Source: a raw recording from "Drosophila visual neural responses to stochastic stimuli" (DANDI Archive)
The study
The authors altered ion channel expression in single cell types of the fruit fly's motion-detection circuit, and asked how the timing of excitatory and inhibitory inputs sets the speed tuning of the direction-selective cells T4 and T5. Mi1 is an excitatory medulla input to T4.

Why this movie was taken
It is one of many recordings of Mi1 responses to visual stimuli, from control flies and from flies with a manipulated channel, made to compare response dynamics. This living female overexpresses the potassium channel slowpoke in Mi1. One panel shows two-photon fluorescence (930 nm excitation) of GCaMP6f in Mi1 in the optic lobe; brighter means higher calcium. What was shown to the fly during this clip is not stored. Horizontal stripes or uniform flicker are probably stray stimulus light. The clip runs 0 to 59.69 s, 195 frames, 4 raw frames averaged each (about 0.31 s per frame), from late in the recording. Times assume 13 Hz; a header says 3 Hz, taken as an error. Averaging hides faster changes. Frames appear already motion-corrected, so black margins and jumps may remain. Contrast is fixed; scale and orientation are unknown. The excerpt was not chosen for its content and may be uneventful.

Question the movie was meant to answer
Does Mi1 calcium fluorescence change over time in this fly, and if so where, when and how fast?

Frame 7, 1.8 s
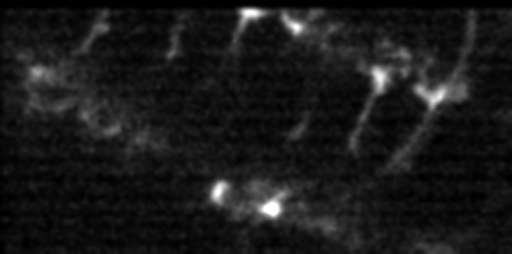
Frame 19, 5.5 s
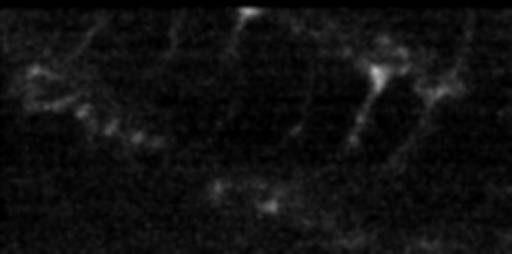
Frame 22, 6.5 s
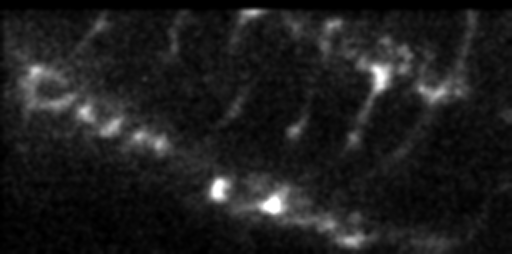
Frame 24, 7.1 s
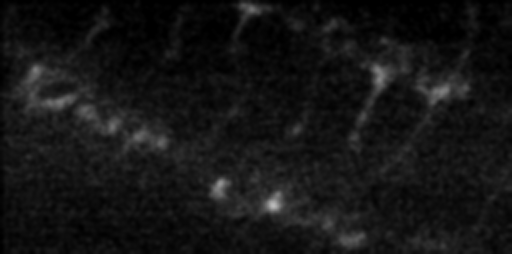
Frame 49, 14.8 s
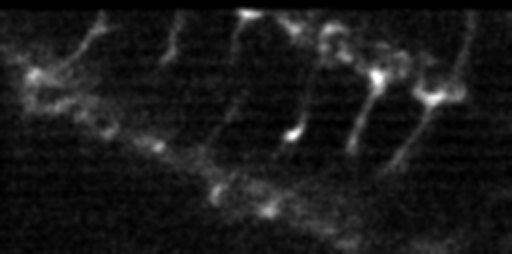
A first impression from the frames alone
Two groups of Mi1 arbors follow a ten-second stimulus cycle with nearly opposite timing. Stripes come in six bouts of about 5 s, starting near 0.6, 11, 20.9, 30.8, 41 and 51 s. The outer forked arbor is strong within each bout, allowing a delay (1.5-3.4, 13.5-15.1, 22.2-23.7, 33.8, 44.0-45.2, 52.6-53.2 s). The lower pair is usually weak late in a bout and strong after it (3.4 vs 6.5 s, 45.2 vs 46.2 s, 53.2 vs 56.0 s). All Mi1 are expected to be ON cells, so a shared change in light should not drive neighbours in opposite directions. Columns may view different screen regions, mean light and pattern contrast may drive them differently, lateral inhibition may act, or the driver may label a non-Mi1 cell. Stimulus-locked movement is the main rival. The opposition is not absolute: both groups are high at 44.0 s, and the pair is at its peak at 51.1 s just as stripes start.

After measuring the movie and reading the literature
One fly neuron favours the opposite stimulus half
In one fly, one labelled visual neuron grew brighter while the screen was probably steady, whereas the lower row of labelled endings was brighter while it flickered, although both shared their faster ups and downs.

Mi1 cells are columnar ON neurons feeding T4 (established). The first reader saw one outer forked arbor glow during striped bouts and the lower rows after them.

Limits first. This is one cell, chosen by eye, over six cycles. The stimulus log, receptive-field maps and a calcium-insensitive channel do not exist here, so cause and cell identity are untested. Its half-mean test gives p=0.061, cycle six is near zero, and regressing out image shift weakens its 10 s locking from p=0.001 to 0.0055, above a threshold corrected for 18 ROIs.

What is seen: stripes alternate every 10.03 s. The fork peaks 4.0 s after stripe onset, the right pair at 7.6 s, the tail of the lower row at 7.5 s. That is about 130 degrees, not opposite, and the traces are weakly positive at zero lag and share faster activity (r=0.58 after removing the cycle mean). A direct test that keeps the shared activity still finds the slow difference in 6 of 6 cycles for fork against pair and tail (p=0.0005 each), but not against a top arbor (p=0.29). T378 is intermediate, and several upper arbors are unlocked.

The puzzle changes when stray light is measured. Its mean barely differs (121 and 114), but its standard deviation is 11 with stripes and 36.5 without, and three other movies agree. Stripes thus mark a steady interval, most likely gray between flicker periods (inference). Higher calcium during flicker is then ordinary, and the fork is the odd one. In three other movies 0 of 26, 0 of 22 and 0 of 23 ROIs preferred the steady half. One control fly has two phase groups, 9 and 6 of 23 ROIs, which argues against a need for slowpoke, but its flicker phase could not be fixed.

Could the processing have made it? Four-frame averaging hides flicker tracking and polarity but cannot by itself give neighbours different 10 s phases; intensity was linearised; about 3% saturation in the pair only clips its peaks. The one-minute excerpt limits cycles and allows chance alignment. A single-plane projection leaves focus shifts possible: sub-pixel shifts differ between halves.

I favour a column with weak net drive, off-screen or suppressed (about 40%). C2 feedback is known to lower Mi1 gain, the nearest paper opened; Tm9 shows variety within a type. New is only the single steady-preferring presumed Mi1 cell. The source paper could not be read; its abstract does not mention this. Raw 13 Hz data with the stimulus log would decide.

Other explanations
1) Spontaneous or state-driven slow activity aligned by chance over six cycles, with the fork selected by eye, about 20%: for, 1 cell, cycle six near zero, log half-mean p=0.061; against, leave-one-out p<=0.011 and 6/6 opposition cycles.
2) Stimulus-locked movement, mainly in z, about 15%: for, fork vs dy r=-0.33, halves differ by about 0.45 px, regression weakens p to 0.0055 and 5/6 cycles; against, phases hardly move (4.0 to 4.2 s) and the late-half change is 1.8-fold. Regression cannot remove z motion.
3) Fork is a non-Mi1 or OFF cell, about 15%: not excluded; shared faster activity argues mildly against.
4) Stray-light leakage, under 3%: nearly equal means in both halves.
5) Slowpoke effect, about 5-10%: 2 of 2 other slo flies lack a steady-preferring ROI and 1 control has two phase groups.
6) Mean-light bouts driving ON cells oppositely: rejected, mean light hardly changes. The contrast, screen-region and inhibition options named by the first reader remain.

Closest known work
Nearest opened: PMC13211874 (passages): Mi1 GCaMP6f under flashes and ternary noise, GABAergic C2 lowers Mi1 gain and sharpens timing. Same cell and indicator, and a possible source of suppression; passages read give averaged responses, no neighbours of opposite preference. 
PMC10882054 (opened, passages): Tm9 cells vary in receptive-field size and temporal response with variable inputs; same idea of variety within one columnar type, but not Mi1. 
Left as new: 1 presumed Mi1 cell more active in the steady than in the fluctuating half while its neighbours do the reverse. 
PMC8371135 (abstract only): contrast-opponent fields in OFF inputs. PMC10752861 (abstract only): normalisation model. PMC7003801: tried, unavailable.

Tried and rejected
Strict antiphase: rejected, zero-lag r is positive. Two clean groups: rejected, 1 cell against a lower row with intermediates. Wave across columns (4.0, 4.9, 5.7, 7.4 s): the last two are not significant raw and x=294 and 248 break the order. Polarity from stray light: median lagged r -0.08 to 0.10 in the main movie, no clear positive control at 0.3 s averaging, so uninformative. Stimulus phase in rec_15982212: ratios 1.2-1.4 at conflicting phases, and a check labelled 82% of its bright pixels stripe-preferring from an unreliable stripe fit, so gray/flicker labels there are withdrawn. The 3 'gray' ROIs of a check all lie on the one fork cell and are counted once. rec_15982579 shows ROI correlations down to -0.74 with no cycle, so negative correlation alone is not proof of stimulus-locked opposition. First period estimate (8.36 s) was wrong and replaced.

